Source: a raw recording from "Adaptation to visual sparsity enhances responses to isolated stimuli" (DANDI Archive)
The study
The authors use two-photon imaging of genetically targeted motion-vision neurons in living, head-fixed Drosophila viewing light and dark patterns, to ask whether and how these neurons adapt to stimulus sparsity, that is, whether contrast changes are rare and isolated or dense.

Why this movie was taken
It is one of many recordings across cell types of the ON (brightening) and OFF (darkening) pathways, and was not chosen for what it shows. A subset of direction-selective T4/T5 neurons, labelled by SPARC, expresses GCaMP6f (brighter = more calcium; metadata genotype nSyb-PhiC31; R59E08 SPARC-I-GC6f; R42F06). Female, 2-7 days old; one optic lobe plane. Top: background-subtracted fluorescence. Bottom: change from each pixel's clip median (grey none, white brighter, black dimmer). This is the first minute of 17 min: 195 frames, each averaging 4 raw frames, about 0.31 s apart at the stated 13 frames/s (the file also carries a conflicting rate of 3). Averaging and smoothing blur fast events. Stimulus identity and times are not recorded; scale is unknown; orientation may be rotated or mirrored. Speckle is photon noise; paired black and white edges may be tissue motion, and faint stripes stray stimulus light.

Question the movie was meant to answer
Does the calcium signal of the labelled T4/T5 neurons change during visual stimulation, and if so where, when and in which direction?

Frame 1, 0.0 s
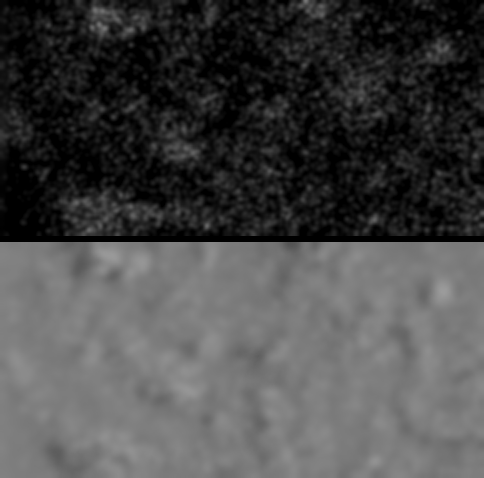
T4 and T5 are the fly's first strongly direction-selective neurons. T4 dendrites in the medulla gather ON (brightening) signals and T5 dendrites in the lobula gather OFF (darkening) signals, each from a few neighbouring points of visual space. Other work shows that differently timed excitation and inhibition make each cell depolarize most to motion in one direction. Calcium then enters through voltage-gated channels, and the axons release acetylcholine in one of four direction-specific lobula plate layers. Here SPARC puts GCaMP6f in only a random subset, so separate patches can belong to different cells or small groups of neurites. The experiment asks whether their responses depend on how sparse the contrast changes are.

At the start the labelled neurons look close to rest: a few dim, diffuse patches, probably clustered dendrites or axon terminals, barely rise above photon noise, as expected for GCaMP6f, which is faint at low calcium. No patch stands out as strongly active. Several carry a dark edge on one side and a bright one on the other, in roughly the same orientation, which fits tissue sitting slightly off its median position better than calcium change. A compact brighter spot near one edge could be weak activity, but its dark neighbour leaves displacement likely. Whether a stimulus is on is unknown.

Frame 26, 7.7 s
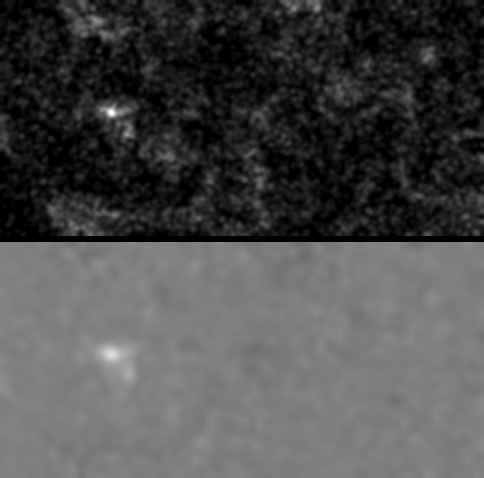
Individual T4/T5 neurites are now taking up calcium one after another, while most of the labelled population stays near rest. A rounded patch brightens around 5.2 s. Around 6.5 s several thin, elongated processes and a few patches rise together, and by 7.7 s they have largely faded. At that moment a compact spot with a short side branch, probably a terminal or dendritic tuft, is much brighter than anything so far. It had brightened only weakly near 2.5 s. These rises have no matching dark edge, so calcium entry explains them better than movement. The paired edges at the start were gone by 1.2 s, which supports the earlier displacement reading.

Each T4/T5 cell samples a small part of visual space, so scattered, brief responses would fit local contrast changes or motion reaching different receptive fields in turn. Spontaneous depolarization could look the same, since stimulus timing is unknown. The fading within about a second fits brief calcium entry followed by clearance and GCaMP6f's fast decay.

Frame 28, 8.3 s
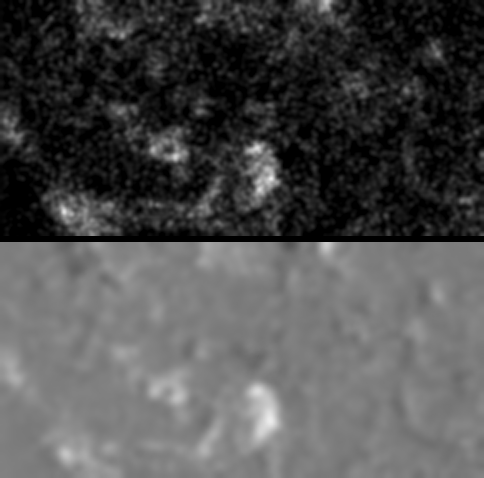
Calcium activity has passed from one small neurite cluster to several others, so different labelled T4/T5 neurites are being recruited in turn. The spot that peaked at 7.7 s is already dimmer at 8.0 s and nearly gone by 8.3 s, while two patches beside it and a larger curved patch farther away light up together at 8.0 s. The two patches then partly fade into a ring-like cluster, but the curved patch widens and its strongest signal shifts along its length, probably as neighbouring neurites or terminals join in. A patch near the tissue edge and a thin process rise last.

Because T4/T5 arbors are arranged retinotopically, contrast or motion reaching adjacent receptive fields in succession could produce this order. The late patch lies off that path, so a single sweeping edge is not established, and spontaneous activity remains possible. Paired dark and bright edges at 8.3 s suggest slight tissue movement, making the weakest changes doubtful; the curved patch brightens too much without a matching dark edge for movement alone to explain it.

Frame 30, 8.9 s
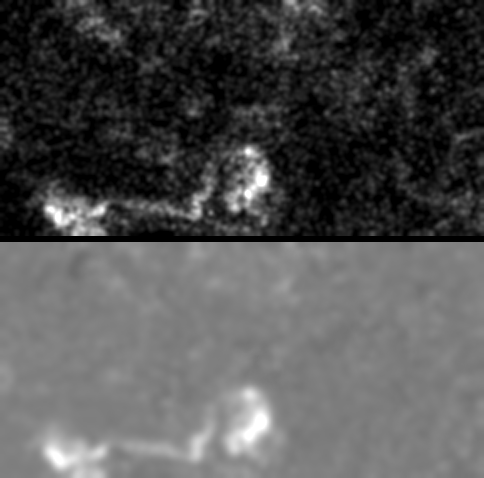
Calcium is now high in what is probably one T4/T5 neuron, or a few neurons running together, with two arbors and the neurite between them active at once. The curved patch and the patch near the tissue edge both strengthen through 8.6 s, and the thin process joins into a nearly continuous bent line between them by 8.9 s. Meanwhile the ring-like cluster fades, so this is not a general rise.

The two arbors could be a dendrite and its lobula plate terminal, though the frames do not show which is which. Depolarization should cross such a small cell within milliseconds, so the edge patch's later rise probably reflects different calcium entry or buffering rather than slow conduction. Its position off the apparent path therefore no longer argues against local visual drive, but stimulus timing remains unknown. The paired edges have mostly gone, so steadier tissue may explain some of the sharpening, but not the sustained brightening of all three parts.

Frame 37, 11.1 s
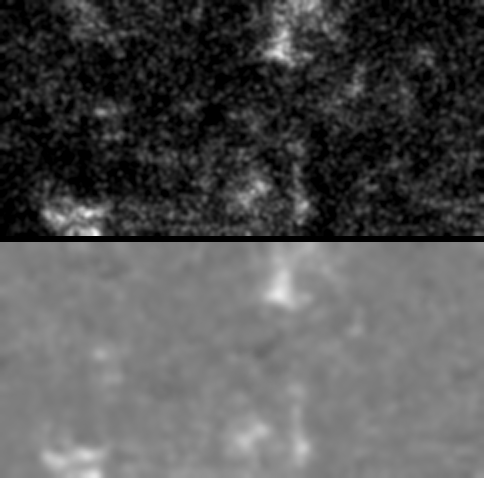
The previously active neuron or small group is now clearing calcium from its arbors, and other labelled neurites are taking over. Both arbors and the neurite between them strengthen until about 9.5 to 9.8 s. The curved arbor then starts down by 10.2 s and loses half its remaining signal between 10.5 and 10.8 s, whereas the edge arbor declines more evenly and still holds about two fifths of its peak at 11.1 s. This shared rise with staggered decline supports one cell or common drive, with slower clearance or longer calcium entry in the edge arbor. The activity lasts over two seconds, longer than GCaMP6f's decay would explain, so depolarization probably kept calcium channels open before drive ended and calcium was cleared.

A separate cluster at the opposite tissue edge rises from about 9 s and peaks near 10.5 s, and a thin process beside the curved arbor appears by 10.5 s, its swollen end brightening by 11.1 s. Staggered receptive-field stimulation or spontaneous activity could explain this. Slight defocus near 10.8 s may exaggerate the drop, but not the process's later gain.

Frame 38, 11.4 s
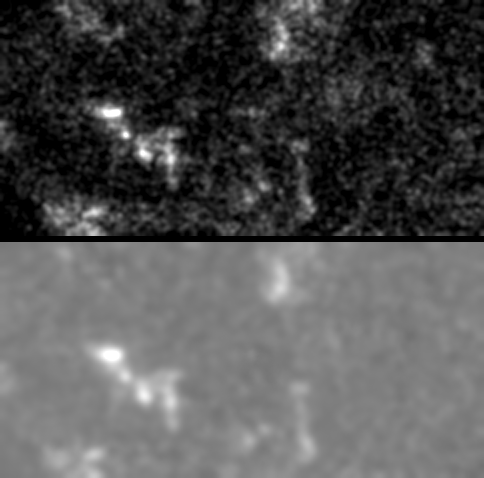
The neurites that opened this burst have abruptly taken up calcium again. The spot that peaked at 7.7 s was faintly raised at 11.1 s and by 11.4 s is the strongest signal in the plane; a string of swellings leads from it to a forked tuft, in the same place and arrangement as the patches that lit up beside the spot at 8.0 s. So one local group is being driven twice, about 3.7 s apart, which is what a repeated or returning stimulus in its receptive field would do, although repeated spontaneous depolarization is possible. The near-simultaneous rise could be depolarization spreading through one connected arbor and opening calcium channels along it, or neighbouring neurites sharing input. The swellings could be axonal boutons, dendritic branches or parts of a neurite crossing the plane. No matching dark edge accompanies them, so movement is unlikely.

Meanwhile the edge arbor, the opposite-edge cluster and the rounded patch between them dim, as calcium is probably being cleared, while the thin process stays active. Activity is therefore still local and staggered.

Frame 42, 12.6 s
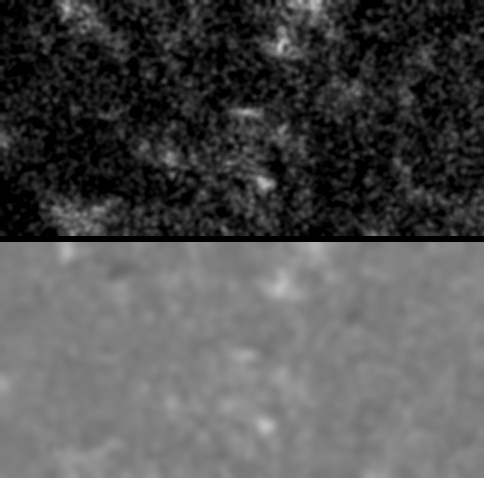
Calcium again passes from the spot to the forked tuft, in the same order and with the same roughly 0.3 s delay as between 7.7 and 8.0 s, so these parts probably belong to neighbouring neurites driven in turn rather than to one simple depolarization. By 11.7 s the spot has lost half its signal while the tuft's two branches reach their peak, about three times their level at 8.0 s. The thin process and an arbor near the tissue edge barely change in that step, so a focus shift is unlikely to explain the handover. Separate calcium entry and clearance within one cell remains possible, but a repeatable order fits adjacent receptive fields crossed twice by the same stimulus better than chance spontaneous events.

The tuft falls sharply by 12.0 s and is almost at rest by 12.6 s, which fits brief drive followed by calcium clearance and GCaMP6f decay. The thin process lasts until 12.0 s before fading. The curved arbor briefly rises again near 12.3 s, to about a quarter of its earlier peak, following the spot and tuft as it did before. The opposite-edge cluster still keeps about a third of its peak at 12.6 s. A small spot and a short neurite are slightly raised, too weakly to establish new recruitment. Most of the plane is nearly quiet again, but without stimulus times this cannot be called the end of a visual response.

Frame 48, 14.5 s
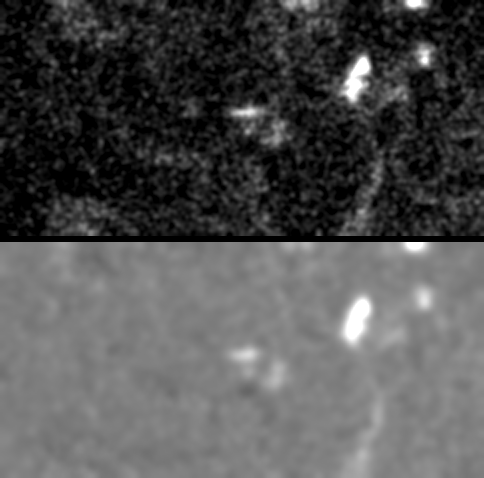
Another labelled T4/T5 neuron, or a few driven together, has taken up a large calcium load after more than a second of near quiet. At 14.2 s a small spot, a fainter patch beside it and a long thin process rise together. By 14.5 s the spot has grown into an intensely bright elongated arbor and a compact patch at the tissue edge has lit up strongly, while the process has changed little. Onset in all these parts within a frame or two suits a shared depolarization. The process could be an axon, whose high surface-to-volume ratio would let calcium rise early, with more calcium channels in the swellings, but its link to the arbor is not visible. The gain has no matching dark edge, so movement cannot explain it.

The short neurite I called too weak at 12.6 s was genuinely being recruited: it strengthens gradually to about 14 s, and a neighbouring patch joins it. This slow build-up suggests sustained or repeated input, unlike the abrupt arbor. Both fit local visual drive or spontaneous activity.

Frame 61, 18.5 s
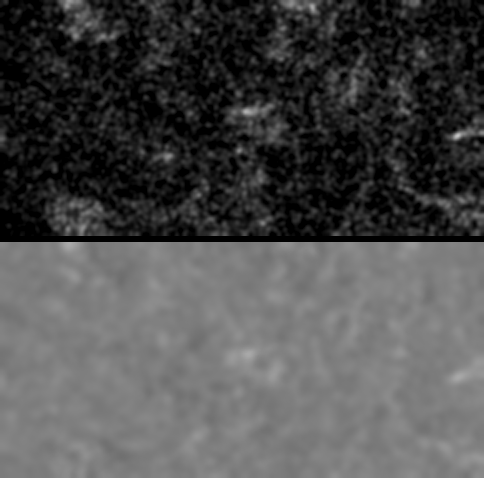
The neuron or small group that flared at 14.5 s has stopped taking up calcium, leaving only weak, local activity. Its elongated arbor has lost more than half its signal by 15.1 s, alongside the nearby spot, and the thin process is lost by 15.4 s. The edge patch declines more slowly, keeping about a third of its peak until 16.0 s before it is lost by 16.3 s. Common drive at onset with different clearance, or longer entry in the edge patch, would explain this. The arbor's signal mostly collapses within about a second, as expected when a brief depolarization ends, calcium channels close and pumps and buffers clear the load; the earlier two-arbor event must have been driven for longer.

The short neurite and its neighbouring patch behave differently: they have been raised since about 12.6 s and stay so for several seconds, dipping at 15.1 s and 16.6 s and recovering at 15.7 s and 17.2 s, before weakening by 18.5 s. Sustained or repeated weak input is likely, since no single calcium entry would last this long, but small focus shifts could produce dips this size. A short process at the opposite edge from 15.1 s is similarly faint and lasting. No large new recruitment follows, and without stimulus times the lull could be absent drive or simply no effective motion.

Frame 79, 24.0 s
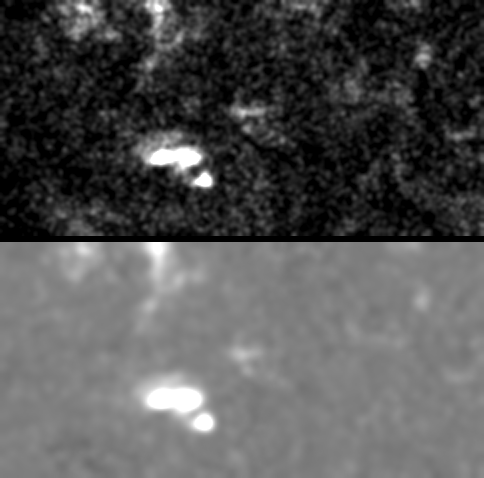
The lull ends as a T4/T5 neuron that had been silent in this form, or a few driven together, takes up a large calcium load. Through 22.2 s most of the plane stays near rest, while the short neurite keeps a modest raised level of about half its 14 s peak, implying sustained weak input. At 23.1 s a compact spot at the tissue edge flares, peaks at 23.4 s and still holds about two fifths of its signal at 24.0 s. By 23.7 s a thin horizontal neurite is faintly visible, and by 24.0 s it has become an intensely bright two-lobed arbor with a smaller swelling beside it. Strong depolarization therefore probably opened calcium channels across both within about a third of a second. They lie where the forked tuft was active near 11.7 s but have a different outline, so a neighbouring neuron is likelier than the same one. The lobes could be boutons or dendritic branches, and the fainter halo finer branches or out-of-focus signal.

A branched process reaching in from the edge rises from 23.7 s, more weakly. It could be the arbor's own neurite or another cell, since no continuous link is visible. Without matching dark edges, movement cannot explain these gains. Such sparse recruitment fits a local stimulus reaching a few receptive fields, but spontaneous activity remains possible.

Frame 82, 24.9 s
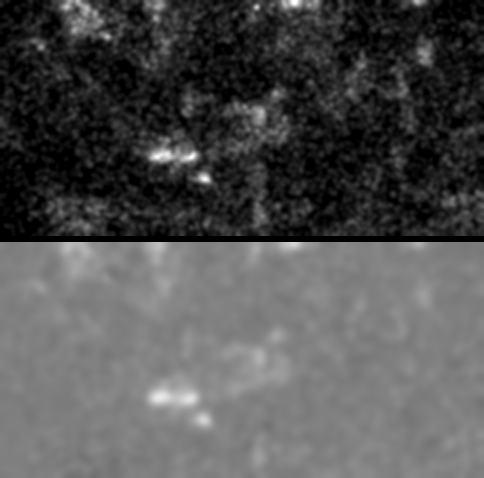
The neuron or small group that flared at 24.0 s is clearing its calcium, so its strong drive was probably brief. The two-lobed arbor and the smaller swelling dim together at each step, supporting a common depolarization or one cell. Both are still well above rest at 24.9 s, as expected if calcium channels have mostly closed while pumps and GCaMP6f unbinding lag behind. As the signal drops, the lobes resolve into a thin, beaded neurite, which favours a string of boutons or varicosities over two large compartments. The branched process at the edge fades too, but its earlier weakening leaves its link to the arbor unproven.

The short neurite behaves independently, peaking at 24.3 s and then giving way to a faint, broader cluster around it by 24.9 s. Neighbouring branches may be receiving weak input in turn, although a small focus shift could contribute. A spot at the tissue edge brightens last, perhaps through new recruitment. Local visual drive and spontaneous activity both remain possible.

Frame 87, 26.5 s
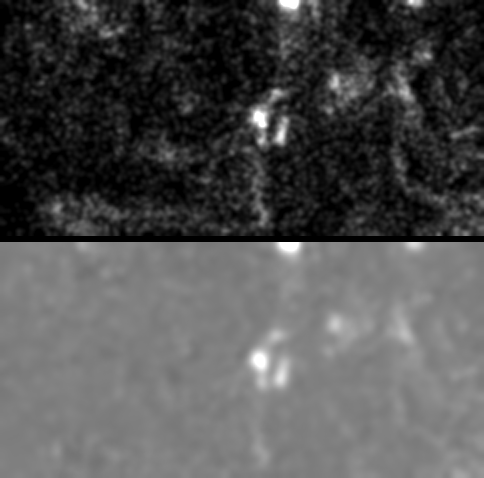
Calcium drive has moved on across the plane to the cluster around the short neurite, while the neuron or group that flared at 24.0 s has almost returned to rest. Its beaded neurite and nearby swelling fade together and are barely visible by 25.8 s, completing the clearance of a brief load. The cluster strengthens by 25.2 s, dips at 25.8 s and climbs to its brightest at 26.5 s, now resolved into a bright knot, an oblique branch and two short parallel branches. A small tissue shift may explain the dip, but not the larger later gain, so this is real recruitment. The parts rise together, suggesting one branching arbor or neighbouring cells with common input; a thin process below also strengthens and could be its neurite.

The edge spot was genuine new activity: it stays bright from 25.2 s, implying sustained or repeated calcium entry. By 26.5 s a rounded patch and a process beyond the cluster also rise as patches at the same edge as the spot fade. Since 23.1 s the sites have therefore lit up broadly in order along one axis of the plane, with onset time following position (rank correlation 0.69 across 16 sites). Motion sweeping over retinotopically arranged receptive fields would produce this order, which isolated spontaneous events would not readily give, although the stimulus record is missing.

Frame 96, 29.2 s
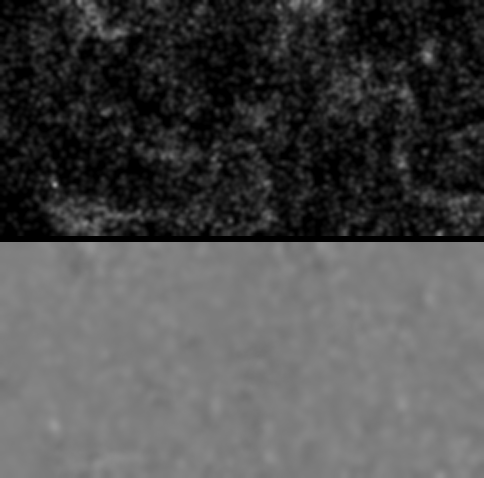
The labelled T4/T5 neurites have lost their calcium drive, and the plane has returned to rest. The cluster, the rounded patch, the process beyond it and both edge spots all drop steeply by 27.1 s. The sustained edge spot is almost gone by 27.4 s, so its long calcium entry has ended too. Voltage-gated channels have probably closed, leaving pumps and buffers to clear the load while GCaMP6f releases its calcium. The cluster's bright knot, which held one of the larger loads, keeps a weak remnant until 28.3 s and is lost by 28.9 s.

Steady resting patches elsewhere make a general loss of focus unlikely. The bent process remains faintly visible without a positive change, so what is left there is mostly resting fluorescence. Earlier activity passed from one site to another, whereas these separate sites decline nearly together. That could reflect shared visual drive ending, but coincident spontaneous offsets are possible, and stimulus timing remains unknown. No new recruitment is convincing by 29.2 s.

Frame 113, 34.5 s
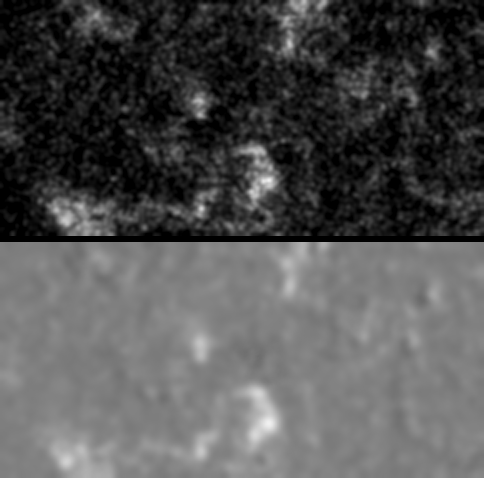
After about three seconds of continued rest, several separate T4/T5 neurites take up calcium almost together, and the drive then passes to other sites. Nothing rises convincingly through 32.0 s. At 32.3 s a compact resting patch flares intensely with an edge spot, joined by 32.6 s by a second edge spot, an oblique process and, more weakly, the central cluster and a short chain of swellings. The compact patch, one edge spot and the oblique process were also raised together at 14.5 s, and the chain is the forked tuft of 8.0 and 11.7 s, so known groups are being driven again. This common onset, following the nearly shared decline near 27 s, makes a visual stimulus pausing and resuming more plausible, though coincident spontaneous activity is not excluded.

The compact patch has lost most of its signal by 33.5 s, fitting brief calcium entry and clearance, whereas both edge spots stay active. The tuft peaks at 33.2 s. A curved arbor begins weakly at 33.5 s and is prominent by 34.5 s, together with the broad corner patch and the oblique link between them: the same two-arbor layout that was active from 8 to 11 s. A spot above it also rises as the central cluster fades. Return of the whole set strengthens the case for one neuron, or a few with shared input, answering recurrent drive. Paired edges at 34.5 s suggest slight movement, too small to explain the arbor's gain.

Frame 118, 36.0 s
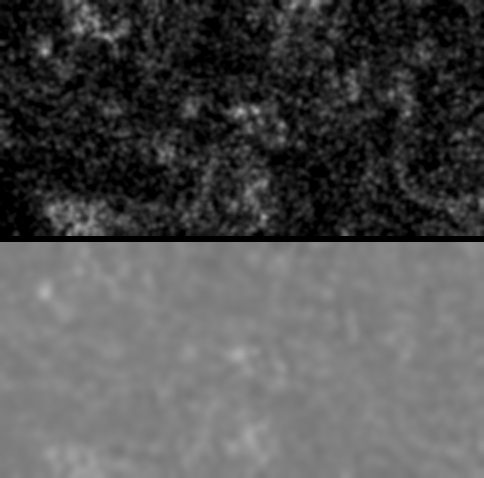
The drive keeps passing between labelled T4/T5 neurites, and by 36.0 s the plane is close to rest. The spot above the curved arbor, only weakly raised at 34.5 s, takes up a very large calcium load by 34.8 s, so that weak rise was probably the start of its response. It dims from 35.1 s and is nearly lost by 36.0 s. This fast rise and slower fall fit a brief depolarization opening calcium channels in a compact terminal or dendritic tuft, then clearance and GCaMP6f unbinding.

The curved arbor declines gradually, to about half by 35.1 s and a quarter by 36.0 s. The corner patch peaks slightly later, at 34.8 to 35.1 s, and then also fades, much as the pair behaved after 9.5 s. The spot peaks after the curved arbor and falls faster once it starts, so it is probably driven separately. The edge sites have also faded.

A small crescent-shaped neurite near the edge is recruited at 35.4 s, then fades by 36.0 s, leaving a weak spot beside it that appeared at 35.7 s. Since 32.3 s recruitment has thus run along the plane in the opposite direction to that of 23 to 26.5 s (rank correlation of onset with position −0.58 across 22 sites). A stimulus moving back across the same retinotopic map would reverse the order in this way; spontaneous activity is a less natural explanation.

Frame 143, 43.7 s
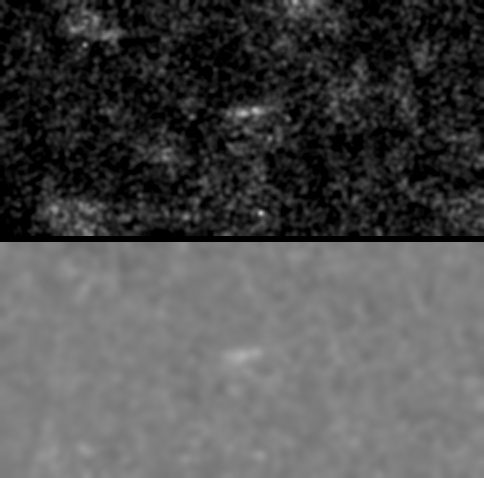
Calcium drive is now confined almost entirely to one small arbor in the central cluster, probably one T4/T5 neuron or a few sharing input, while the other labelled neurites stay near rest. Its short, bar-like neurite is the one that was raised for about ten seconds from 12.6 s. It is weakly raised at 36.0 and 37.2 s, strongly loaded by 38.5 s together with the fainter branch beside it, and peaks at 38.8 s. About two thirds of the peak remains from 40.0 to 40.9 s, longer than GCaMP6f decay after one brief entry would allow, so depolarization was sustained or repeated. No matching dark edge suggests movement.

The neurite dims by 41.2 s, recovers briefly at 41.8 s to about half its peak, and stays only weakly raised from 42.5 to 43.7 s, as channels mostly close and calcium is cleared. The rebound suggests further input rather than simple decay, though a focus change could contribute. A thin process nearby rises slightly at 40.0 s and is lost by 41.2 s, with no visible link to the arbor. This cell thus answers for many seconds on two occasions when most others are quiet, which suggests a different stimulus preference, such as a maintained or repeated local contrast, or a spontaneously depolarizing cell.

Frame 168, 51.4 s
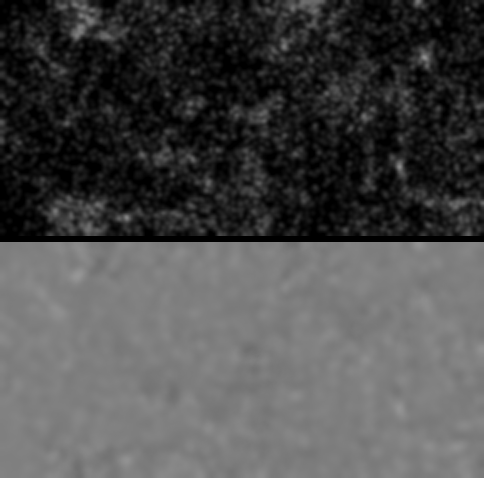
T4/T5 activity stays sparse and moves across the plane in order, ending in rest. The bar-shaped neurite has lost its extra calcium by 44.6 s, just before a short process at the opposite tissue edge is loaded at 44.9 s; that process is quiet by 45.8 s, fitting brief channel opening followed by clearance.

At 46.5 s a spot beside the bar-shaped neurite flares and fades within about a second. A small patch with a fainter neighbour follows, rising at 47.4 s and peaking at 47.7 s. At 48.0 s part of the resting patch at the tissue edge lights up strongly, the bar-shaped neurite flickers for one frame, and at 48.3 s a spot with a short tail reaches its peak. The spot then weakens while the edge patch dips and brightens again, as a curved arbor, near 50 s, perhaps with a second input. Onset follows position closely here (rank correlation −0.88 across 10 sites), in the same direction as from 32 to 36 s. Motion across adjacent receptive fields would explain such an orderly passage, with each neurite active for about a second, better than unrelated spontaneous events. Slight movement around 49 s may shape the weaker signals, but the edge patch brightened before and after it. By 51.4 s almost all the added calcium is cleared.

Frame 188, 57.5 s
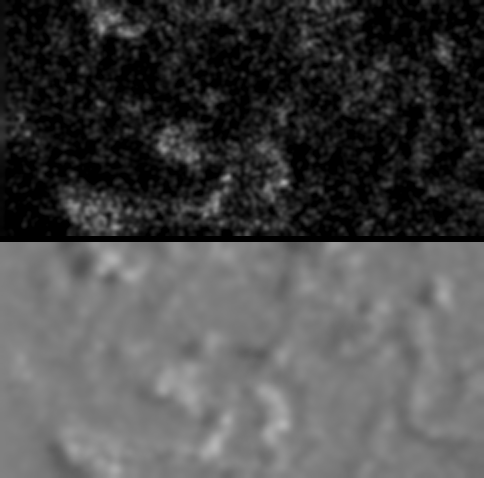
The labelled T4/T5 neurites stay near rest for about five seconds, then the brain moves as several known sites begin to take up calcium. From 51.4 to 56.6 s only faint changes appear, such as a weak spot in the central cluster at 53.5 s, none clear enough to count as calcium entry. Quiet neurites fit absent or ineffective visual drive, but the stimulus is unknown.

By 57.5 s, resting patches in widely separated parts of the plane have shifted the same way, each leaving a dark edge behind, about twice as far as at 8.3 s. Such common displacement points to tissue moving, probably pushed by the fly's muscles or gut, not to neurons depolarizing together.

A rounded patch, an oblique process and a curved neurite gain more than their dark edges account for, and they still exceed their resting level once the displacement is allowed for. They are the tuft site, the link and the curved arbor that lit up together near 8.3 s, also during a smaller movement. The rounded patch was already slightly raised from 56.6 s, before the largest shift. Real calcium entry is therefore likely, though a depth shift could add to it. Input linked to the fly's movement is one possible cause; a visual stimulus that also provokes movement is another.

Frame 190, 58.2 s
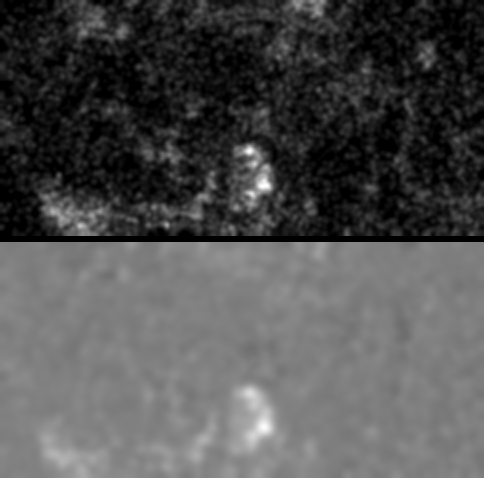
The two-arbor group of 8 to 11 s is taking up calcium again in its own right, with the same layout: the curved arbor, the corner patch and the oblique process and thin neurite between them. With the displacement allowed for, the curved arbor rises steeply at 57.8 s while the tissue is still displaced and is brightest at 58.2 s, when the resting patches have slid back and their paired edges have almost vanished. The corner patch and the oblique process also rise at 57.8 s and hold that level at 58.2 s. Movement or a depth shift should have reversed with the tissue, so continuing depolarization with channels open explains these rises better. The curved arbor now resolves into several swellings along a crescent, probably boutons or dendritic branches. That the same parts come on together for a third time favours one T4/T5 neuron with two arbors, or a few that always share input.

The rounded patch instead loses most of its signal by 57.8 s, while the tissue is still almost as far displaced as at 57.5 s. That argues for brief calcium entry ahead of the two arbors, the order also seen near 8 s, rather than for a focus change alone. The group's drive could be recurrent visual input or input linked to the fly's own movement; a chance spontaneous event is less likely to reproduce this order.

